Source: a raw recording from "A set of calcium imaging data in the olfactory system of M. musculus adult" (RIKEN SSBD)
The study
In vivo two-photon GCaMP imaging of sensory neurons, their axon terminals in glomeruli, and mitral/tufted cells, comparing activity during nasal airflow and during odors at several dilutions.

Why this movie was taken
It is one trial of a concentration series with benzaldehyde and valeraldehyde mixtures; this one is a no-odor blank (inferred from the file name). A living, tracheotomized adult mouse expresses GCaMP3 (brighter when calcium rises) in mitral/tufted cells; that these are their dendrites in glomeruli is inferred. Artificial sniffing, one cycle per 0.6 s (inferred). Stimulus and breathing traces are absent; odor onset in the odor trials, about 55 s, is inferred. Both panels show the same 509 x 24 µm strip, 0.66 µm per pixel, enlarged 3x. Top: fluorescence, fixed contrast, gamma 0.8, lightly smoothed. Bottom: dF/F against the mean of 48-53 s: black no change, red +30%, yellow +80%, white +150% or more, blue -25%, cyan -50%. 207 frames, 0.106 s apart, each the mean of 3 scans, from 48.0 to 69.8 s of a 73 s recording. 4 µm blur in dF/F, detector offset not subtracted, no motion or bleaching correction.

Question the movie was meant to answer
Without odor, does fluorescence in the strip change over time, and if so where, when, and with any relation to the sniff cycle or to the odor period of other trials?

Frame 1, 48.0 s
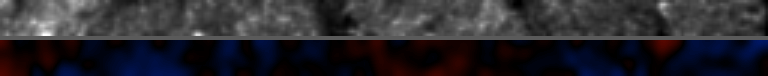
The strip probably crosses several glomeruli of the olfactory bulb, where sensory axons carrying the same odorant receptor synapse onto the apical dendritic tufts of mitral and tufted cells. GCaMP3 brightens when calcium enters those dendrites through glutamate receptors and voltage-gated channels, so it reports synaptic drive and spiking, slowed by the indicator. Periglomerular and short-axon cells inhibit the same tufts. In other work, nasal airflow alone can drive sensory neurons, partly through their mechanosensitivity, and entrain mitral/tufted cells to the sniff. This blank asks how much activity airflow and the bulb's own circuits produce without odor. One 0.6 s sniff spans about six frames, enough to follow a rhythm.

At 48.0 s the dendrites rest near their baseline calcium. Finely mottled neuropil, as expected of intertwined tufts, is divided by dark gaps into stretches roughly 100 µm wide, which fits neighbouring glomeruli separated by unlabelled cells and processes. A few brighter spots may be thick dendrites or cells with more GCaMP3, since raw brightness mixes expression with calcium. Changes from baseline are weak and of both signs, nearly all within about 6-8%. They could be a moment in the sniff cycle, spontaneous activity, photon noise or slight tissue motion; one frame cannot separate these.

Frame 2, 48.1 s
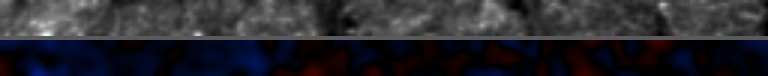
The dendrites show no large calcium event over this tenth of a second, though neighbouring stretches may already be moving in opposite directions. The tufts at the near end slip from baseline to about 3-4% below it, erasing their slightly raised patch, while the neuropil just beyond them climbs from about 4% below toward baseline. Such small shifts, averaged over tens of micrometres of neuropil, exceed most of what photon noise would leave. The finer patches, including the slightly raised one in the middle of the strip that breaks into pieces, reshuffle within one frame. GCaMP3 usually decays too slowly for that, so these are probably mostly noise or slight tissue movement.

Tufts in different glomeruli could be at different phases of a sniff-driven rhythm, one falling to its trough as its neighbour leaves its own. Two frames cover only about a sixth of a cycle, so the difference would have to recur about every six frames to support that.

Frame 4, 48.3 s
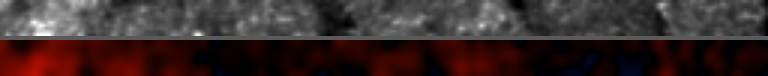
Calcium now probably rises in the mitral/tufted dendrites of the first stretches of neuropil. They swing from slightly below baseline to above it within one frame and climb further in the next, reaching roughly 20% above baseline in the brightest tuft region. Neuropil near the middle of the strip follows more weakly, mainly in the last frame, while the far stretches stay mixed and near baseline.

Photon noise should not build up in one direction across a patch tens of micrometres wide, so this fits real calcium entry better than the earlier flicker. A rise over about 0.2 s is plausible for GCaMP3 if a burst of sensory input reaches these tufts. Nasal airflow could supply it without odor, and stronger drive to some glomeruli would explain the uneven spread. The earlier dip there may then have been the trough of a cycle.

A small focus shift could also brighten tissue regionally. Only a decline and a return about 0.6 s later would link the rise to sniffing.

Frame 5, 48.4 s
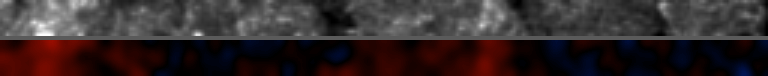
Calcium in the mitral/tufted dendrites has probably passed its first peak and begun to fall, unevenly between stretches of neuropil. The brightest tufts at the near end stay above baseline but slightly weaker and over a smaller area, while the neuropil just beyond them has dropped by more than half. In the middle of the strip, the tufts stay modestly raised, most clearly beside the dark gap at the far edge of that stretch. The far stretches remain near baseline, with more small patches below it.

The surviving patches overlap those of the previous frame, unlike the earlier reshuffling flicker, so a real, weak calcium signal is more likely there. Incomplete decline within 0.1 s suits GCaMP3's slow decay. The neuropil that falls fastest was also slightly ahead on the way up, so it may belong to a glomerulus driven earlier in the sniff; noise is a weaker explanation. If airflow drives these tufts, the next rise should come at about 48.8-48.9 s, in the same stretches.

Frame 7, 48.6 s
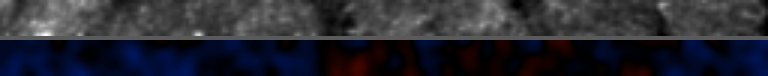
Calcium in the mitral/tufted dendrites of the first stretches of neuropil falls through the baseline, ending the small rise. The brightest tufts weaken steadily, still slightly raised midway, and by 48.6 s nearly all the neuropil up to the wide dark gap lies about 4% below baseline. Just beyond that gap the tufts keep a faint, broken elevation, while the farthest stretch dips. The split at the gap hints that separate glomeruli follow different time courses, though these differences are close to the noise.

Dropping below baseline need not mean active suppression, because the reference averages many sniffs and any trough would fall under it. Less sensory drive, with calcium extrusion and perhaps periglomerular inhibition, could produce this. The same stretches were low at 48.0-48.1 s, so low-high-low fits one 0.6 s sniff cycle. The fall is brisk for GCaMP3, so slight tissue movement may contribute. Tracheotomy separates breathing from nasal airflow, so breathing movement need not share this rhythm.

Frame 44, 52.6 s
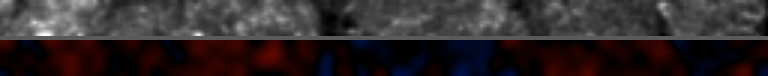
The mitral/tufted dendrites at the near end go on cycling with a 0.6 s rhythm, but on a lower level than before. After seven sniffs since the last note, each followed by a fall, their crests have shrunk from about 14% above baseline at 49.6 s to 3-5%, because the level beneath them dropped by roughly 8% between 50 and 51 s. In the last cycle they crest at 52.0 s, fall to about 11% below baseline at 52.3 s and return just above it by 52.6 s. The constant size of the swing suggests that sniff-driven input persists while resting calcium, excitability or focus shifts beneath it.

The other stretches differ. The neuropil just beyond the near end crests about one frame earlier. Tufts just before the wide gap stepped up slightly at about 51.2 s, when their neighbours were low, and stay 2-5% raised. Those beyond the gap sank with the near end, from about 3% above baseline to 1-4% below. The dimmer stretch after them crests about 0.1 s before the near end. Glomeruli driven at different sniff phases would explain this timing; the slow drifts could be glomerulus-specific activity or a small focus shift.

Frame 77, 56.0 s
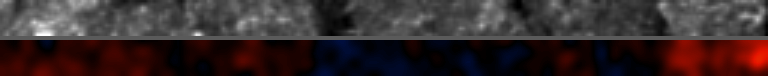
The mitral/tufted dendrites of the farthest glomerular stretch now undergo a calcium rise of their own, though no odor is given. Their tufts were near baseline until 55.3 s. They rise about 6% at 55.5 s, sag without fully resetting, then climb to 10-12% above baseline by 56.0 s. The brightest loop of dendrite or cell at the strip's end gains about 25% and keeps its shape, so real calcium is likelier than displacement. The rise stops at the dark border with the next stretch, which suits input to one glomerulus.

The near-end tufts change at the same moment. After sinking to their lowest troughs, about 16% below baseline at 54.7 and 55.3 s, they swing up by some 26% within 0.2 s, the sharpest swing so far, then dip and recover by 56.0 s in step with the 0.6 s rhythm.

The far stretch begins within a frame or two of its response in this series' odor trials, where it is among the first and strongest to respond. Odor traces or a flow switch are therefore plausible; coincidence remains possible in one trial. Tufts beyond the wide gap stay 1-4% low, and those before it flared briefly, by about 10%, at 53.1 s.

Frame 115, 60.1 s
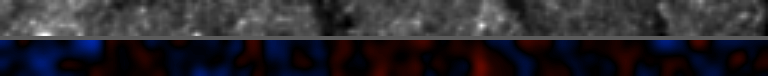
The mitral/tufted dendrites of the farthest glomerular stretch kept bursting once per sniff, at about 56.0, 56.7, 57.2 and 57.8 s, before fading by about 59 s; they are now back at baseline. Counting the small rise at 55.5 s, their response spanned about five sniffs, so a raised gain on the sniff cycle describes it better than a single burst. With no odor supplied, a trace of odor or an airflow disturbance could do this, as could spontaneous activity.

The near-end tufts meanwhile cycled on a rising level. Their crests grew from about 8% above baseline at 56.1 s to 17-19% from 57.9 s, with patches near 25% at 59.7 s, before the fall to about 4% below at 60.1 s. Tufts just beyond rise and fall sooner, while those before the wide gap barely join in, suggesting glomerulus-specific drive.

Beyond the wide gap, the tufts recovered from about 57.5 s, and now crest 3-6% above baseline about when the near end does. Recovery argues against bleaching. However, the fine texture of every stretch changed progressively from about 55.5 to 60 s, as if the tissue slid slightly through the focal plane. The slow elevations, especially the strongest spot beside the gap edge, may partly be that; the sniff-by-sniff changes are too fast to be.

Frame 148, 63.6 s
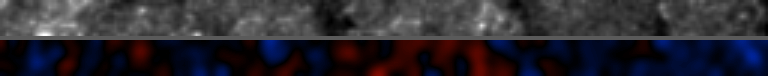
The near-end mitral/tufted dendrites still fill with calcium once per sniff, without odor, and the cycle has kept its size. Their mean signal climbs from about 6% below baseline at 63.0 s to 13% above at 63.3 s, with patches above 20%, then falls back below it by 63.7 s. The crest again lands on the 0.6 s rhythm counted from 48.3 s. Tufts just beyond them rise and crest one frame earlier, as in earlier cycles. A repeated lead fits glomeruli with different phases of airflow-driven input better than noise does.

The farthest stretch dropped earlier in this period. Between 60.9 and 61.3 s it went from about 4% above baseline to 5% below, while the dimmer stretch before it briefly rose about 7%. This falls near the end of the odor period in other trials, so a flow switch is possible, but the two changes are small. The far tufts remain about 5% low, returning to baseline only around the crest.

Beyond the wide gap, the tufts stay 3-8% above baseline through the whole cycle, with a small crest at 63.3 s. Tonic activity under weak sniff drive could explain this, as could the altered focal plane, since their fine texture has stayed changed since about 60 s. Uniform bleaching cannot explain opposite drifts.

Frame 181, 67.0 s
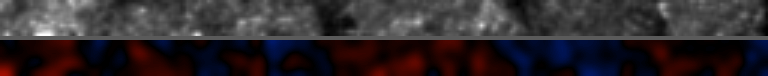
The mitral/tufted dendrites keep cycling with the sniff, with no sign of a growing response so late in the blank. Near-end calcium falls to about 6% below baseline at 66.6 s, jumps between 66.7 and 66.8 s, and crests about 11% above at 66.9 s, with patches near 20%, still in step with the 0.6 s rhythm. Tufts just beyond are already rising at 66.7 s, crest at 66.8 s and fade first. This repeated lead of about one frame strengthens the case for glomeruli with different phases of airflow-driven input or inhibition, although local movement could also differ in timing.

Beyond the wide gap, the tufts remain raised by a few percent but dip nearly to baseline near 66.7 s, so a weak sniff rhythm rides on their elevation. The farthest tufts recovered from their earlier low during this period and now sit slightly above baseline. Such reversible drift argues against bleaching and suggests slow changes in excitability or inhibition, or wandering focus; the bright rim beside their dark border may partly be displacement.

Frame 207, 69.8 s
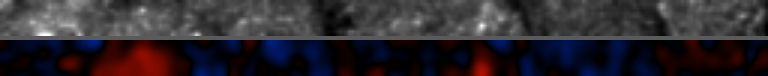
The mitral/tufted dendrites end the blank still cycling with the sniff, while the level beneath the near-end cycle falls. From about 67 s near-end crests shrink to 3-10% above baseline and troughs deepen to about 11% below, so the swing survives as the raised level of the preceding seconds is lost. The neighbouring tufts keep their own level and their small lead. They are already about 8% above baseline at 69.2 s, when near-end tufts are still low; the near end reaches only a faint crest at 69.3 s and then its trough at 69.6-69.7 s. The neighbours rebound from 69.7 s, about 0.6 s after their previous rise. The lead, near 80 ms, has not grown since the start; the near end's lower level only makes it easier to see. Different timing of sensory drive or inhibition probably explains it.

Beyond the wide gap, the elevation has mostly gone, although the tissue's fine texture has not reverted, so a simple return of focus is an unlikely cause. One small spot at that stretch's far edge still brightens, fades by 69.7 s and returns, through calcium, displacement or both. The farthest tufts also dip weakly at 69.5-69.6 s. Airflow probably drives weak, uneven rhythms over slow drift in this blank.

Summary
In an olfactory bulb glomerulus, sensory axons excite mitral/tufted dendrites while local interneurons restrain them. Calcium entering those dendrites brightens GCaMP3, which reports a slowed version of drive and spiking. Nasal airflow can supply that drive without odor; in anesthetized mice about two thirds of tufted cells and a fifth of mitral cells lock to the sniff at baseline [PMC7378796].

Near-end dendrites gained and lost calcium 36 times in 21.8 s, one crest every 0.60 s, swinging about 8-10% either side of a wandering level. That level sank between 50 and 51 s, was lowest at 54-55.3 s, rose after 55.4 s to a maximum around 57.5-60 s, stayed raised until about 66.5 s and fell again.

Other stretches cycled more weakly, each at its own phase. The farthest brightened with each of about five sniffs from 55.5 to 58 s, dropped at about 61 s and recovered by 65 s. Tufts beyond the wide gap were 1-4% low from 51 to 57 s, raised from 58 to 67 s, then back near baseline. Glomerulus-specific drive and inhibition probably explain much of this mosaic.

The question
Largely answered for the rhythm, not for the odor period. Fluorescence does change without odor. The near-end rhythm keeps its phase to within about 15 ms throughout, and the neighbouring stretch has the same 0.60 s period in four odor trials. That fits a machine-driven sniff and makes an aliased heartbeat unlikely. Its size follows local brightness rather than edges, and sideways movement at this rhythm is only about 0.1 µm, so calcium is the likelier source; movement in depth and the missing airflow trace leave it inferred.

A relation to the odor period is suggestive. At 55.3-55.5 s the near end made its sharpest swing of the trial and the far stretch began its bursts, within a frame or two of the odor onset seen in the odor trials. The far drop near 61 s also falls close to the end of the odor period. A flow switch or residual odor could do this: some lateral-bulb glomeruli respond to clean-air flow changes [PMC6768483]. But the focal plane also slid between about 55.5 and 60 s, the level drifted before 55 s, and one trial cannot exclude coincidence.

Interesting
1. Neighbouring stretches crest at fixed, different sniff phases, with sharp steps between them. The neighbour leads the near end by about 80 ms in every part of this trial and by 70-80 ms before odor in the four odor trials; the dim stretch before the last border leads by about 200 ms. Glomeruli may receive airflow drive or inhibition at different times. Confidence in the lag is high, in its cause moderate. Imaging sensory axon terminals against an airflow trace would show whether it arises in the nose or the bulb.

2. The level beneath the rhythm wanders by several percent over seconds, differently in each stretch. The tissue's texture changed lastingly by about 60 s, so part of the rise is probably a focal shift; yet levels fell after 67 s without the texture reverting, and the early drift preceded the shift. The drift is certain, its neural origin is not. A calcium-insensitive red marker, focus tracking and stopping airflow would separate the causes.

3. The farthest stretch burst with about five sniffs and stopped at a dark border, keeping its shape as it brightened. Its onset matches the odor trials, where it responds early and strongly, which favours a valve transient or trace odor over chance. Confidence is moderate to low from one event. Repeated blanks with valve timing shifted or omitted would distinguish these.

